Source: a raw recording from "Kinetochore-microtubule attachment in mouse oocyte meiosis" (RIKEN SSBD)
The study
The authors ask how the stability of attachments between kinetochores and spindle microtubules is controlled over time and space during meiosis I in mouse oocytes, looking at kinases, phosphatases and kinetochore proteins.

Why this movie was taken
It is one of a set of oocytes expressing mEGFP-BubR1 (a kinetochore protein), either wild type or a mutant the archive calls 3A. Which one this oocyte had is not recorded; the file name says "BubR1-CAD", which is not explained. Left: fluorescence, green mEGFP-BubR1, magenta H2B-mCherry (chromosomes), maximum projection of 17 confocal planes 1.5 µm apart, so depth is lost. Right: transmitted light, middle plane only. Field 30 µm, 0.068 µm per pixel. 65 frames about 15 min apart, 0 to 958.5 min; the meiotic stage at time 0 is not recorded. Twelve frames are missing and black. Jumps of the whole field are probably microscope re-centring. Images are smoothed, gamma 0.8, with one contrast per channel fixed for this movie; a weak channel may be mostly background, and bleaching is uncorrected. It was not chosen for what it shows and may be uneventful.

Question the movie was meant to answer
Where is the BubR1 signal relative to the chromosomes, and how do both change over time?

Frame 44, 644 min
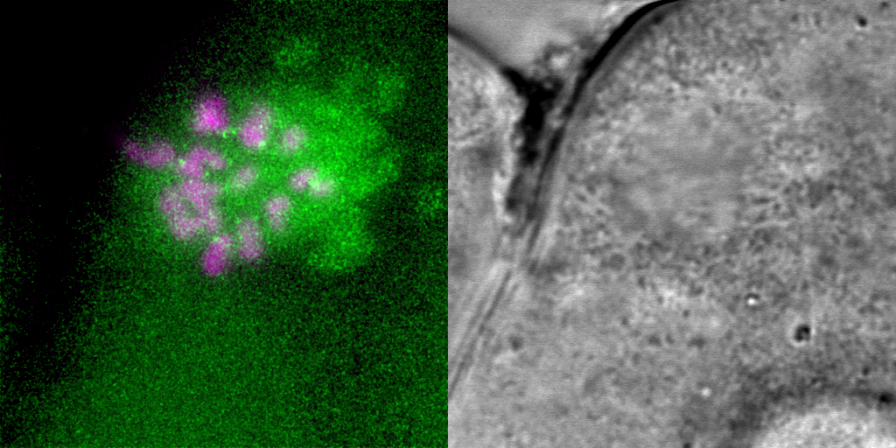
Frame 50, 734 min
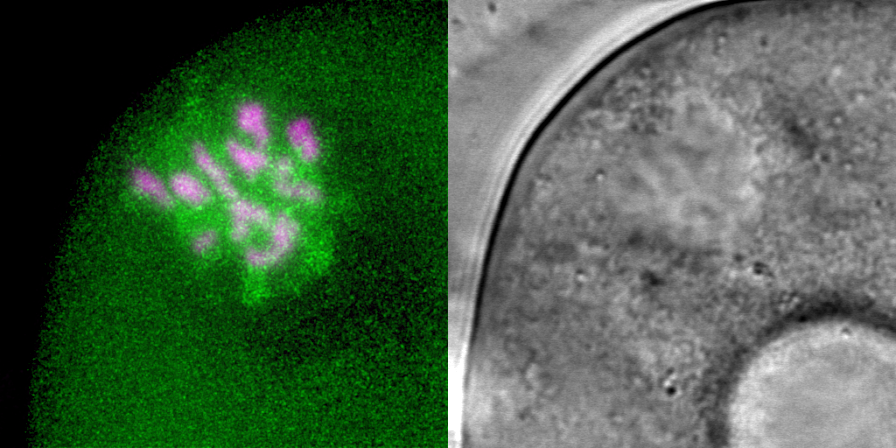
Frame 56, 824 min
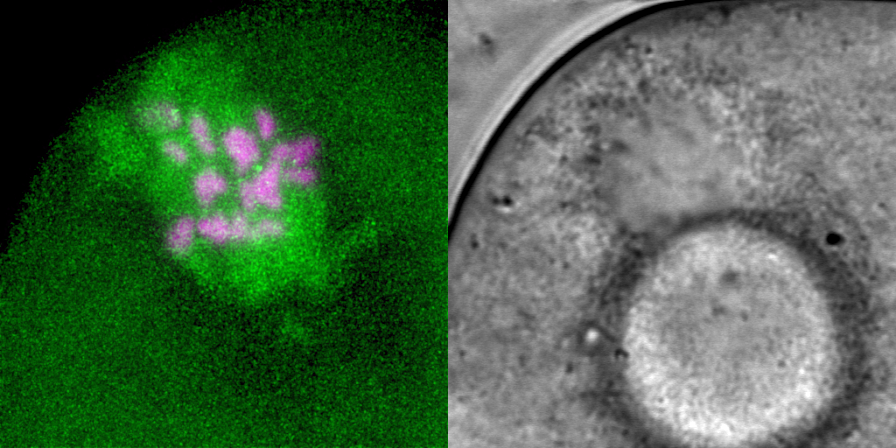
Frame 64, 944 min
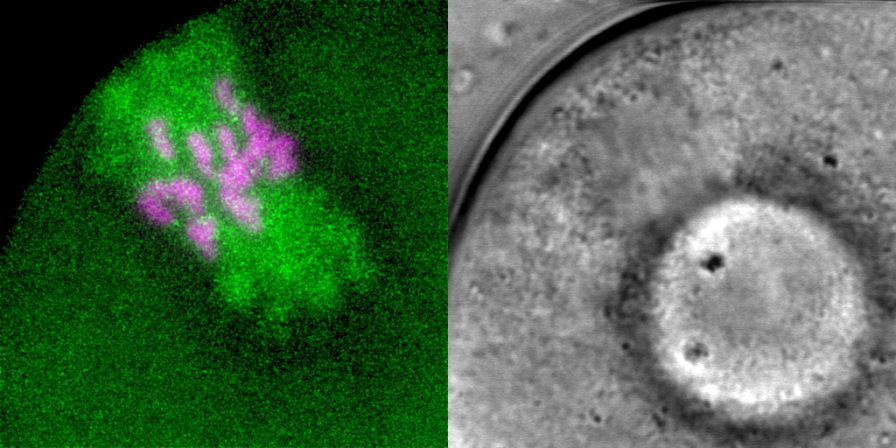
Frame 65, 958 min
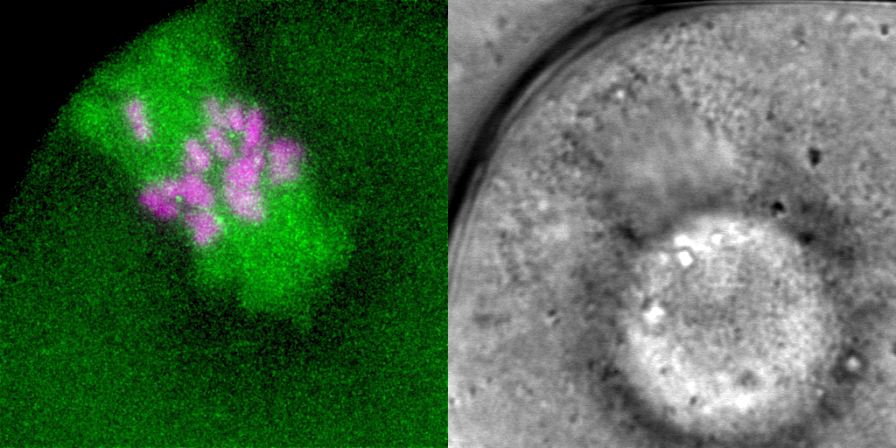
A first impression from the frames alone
Stray chromosomes repeatedly lie toward the cortical pole, with no comparable inner strays. Seen: single bodies stand well clear of the group on the cortical flank at 764-809 min (at 809 one touches the cell edge), two at 869 min, and one deep in the cortical polar zone at 958 min. Between these times they are back in or near the group. The shown frames have no comparable excursion to the inner pole. Known: cortical signals can make the two halves of an oocyte spindle unequal and can bias which attachments are unstable. Inference: chromosomes may be captured preferentially by the cortical half-spindle, or released less readily from it, giving a one-sided cycle of error and correction. Against this: there are only a few events, identity across 15 min gaps is uncertain, and the inner pole may be distorted or hidden near the oil droplet.

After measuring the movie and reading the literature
Stray egg chromosomes seen toward the cell edge
In one mouse egg, about two chromosome excursions late in the movie went toward the cell edge and none went inward, but the same egg shows an inward stray earlier and another egg shows one later, so this looks like slow chromosome alignment rather than a bias toward the edge.

The tests that would decide this (depth, microtubules, kinetochore attachment, many oocytes) cannot be run on these projections, and the test that could be run came out against a one-sided rule. Extending the same measurement to frames just before the listed window finds a stray chromosome on the inner side of the same oocyte at frame 45, 5.5 µm from the median and 4.4 µm from its nearest neighbour.

Within frames 50-65 the first reader was right about what is visible. Isolated bodies stand on the cortical side in 6 of 13 readable frames and on the inner side in none, with little effect of threshold or of axis. The farthest is 8.8 µm out. But frames are not events. One body accounts for frames 52-59 and returns to the group at frame 60; links across these frames are clear. It did not return in between, as the reader thought: it is still 5.7 µm out at 824 min. Frame 65 is probably a second excursion. The second body noted at 869 min lies sideways rather than poleward, and a dim third one is also out. So there are about two late outward events. Two of two has a chance of one in four, and counting frame 45 makes it two of three.

Other oocytes do not rescue the rule. L9, after alignment, has no outward event and one inward. L7 has one borderline inward frame, and its outward detections coincide with probable polar-body chromatin. L14 never reaches anaphase in readable frames.

Chromosomes that go to a pole and return are known in mouse meiosis II: 3D tracking shows travel of 6-7 µm, and up to 15 µm, before alignment (PMC6680117), and scattered chromatids return after cohesin loss (PMC9858517). What is odd here is lateness: about 285-490 min after anaphase, against about 2.5 h to alignment in that study. The spindle was also still elongating from a nearly round form when the first excursion began. I infer slow or faulty alignment in one oocyte carrying an unspecified BubR1 construct; the cause is untested.

Projection could distort distances, and the stray is out of focus at frame 56, though it would not make a one-sided gap. The oil droplet closes on the inner side from frame 56 and cannot be fully excluded as a reason for late sidedness. A stronger cortical half-spindle is known in meiosis I (PMC6063951), but nothing here measures it. The source text was not reachable; its abstract does not mention this.

Verdict: late cortical strays are real in one oocyte; the absence of inner strays holds only inside the window; biased capture is not supported.

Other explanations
1. Biased capture or release by the cortical half-spindle: about 0.06. For: about 2 of 2 late excursions cortical; cortical half of the MI spindle has 1.27-fold more tubulin (PMC6063951). Against: inner strays in this movie (frame 45) and in L9 (frame 58). Counting frame 45, 2 of 3 are outward; adding the early frame 42-43 detections as one event, 3 of 4 (one-sided chance 0.31).
2. Oil droplet hinders inner excursions in the window: about 0.08. For: the droplet closes on the inner side from frame 56, and the inner stray at frame 45 precedes it. Against: the inner green region stays bright for 8-11 µm from frame 54 on apart from 7.7 µm at 54; strays began in frame 52 before the droplet abutted the spindle.
3. Spindle tilt/projection alone: about 0.05. Gaps on one side are not explained by tilt, but depth is lost and the frame 56 body is dim and blurred.
4. Polar-body chromatin in projection: about 0.03. Magenta lies outside the cell at frame 42 and such chromatin triggers the rule in L7, but the late body here rejoins the group by frame 60.

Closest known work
PMC6680117 (passages read), nearest: 3D tracking of mouse oocyte chromosomes from anaphase I to metaphase II. Same: poleward excursions and return, up to 15 µm, pole-near chromosomes syntelic. Differs: complete within about 1-1.5 h of prometaphase II; passages read do not compare cortical with inner poles. What is left as new: only the lateness in one oocyte; the cortical sidedness is not established.
PMC9858517 (passages read): eggs with partly degraded Rec8, scattered single chromatids return to the equator (about 62% in 3 h). Same: stray and return in metaphase II. Differs: induced cohesion loss; no cortical bias in passages read.
PMC6063951 (passages read): cortical half of the MI spindle has more tubulin and greater stretch. Differs: meiosis I, aligned bivalents, no strays.
PMC8448345, PMC3690527 (abstracts only): Cdc42/RhoA cortical polarity; no stray bias mentioned.
PMC7363986 (passages read): summarises the probable source paper's meiosis I model.

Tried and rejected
Nearest-edge axis and halo axis agree on sidedness in the window. Edge-to-edge gap alone missed strays joined by faint signal. Automatic edge direction is wrong in L9 before frame 51 and in parts of L7, so a hand-set direction was used. My earlier idea that one body could be followed from frame 43 through the window was tested by linking and is not secure before frame 52. My earlier statement that no stray is half-bright was wrong for a second body in frame 58. Tests that could not be run: original z-stacks, tubulin and centromere markers, more oocytes, Cdc42/Ran inhibition, BubR1 genotype.

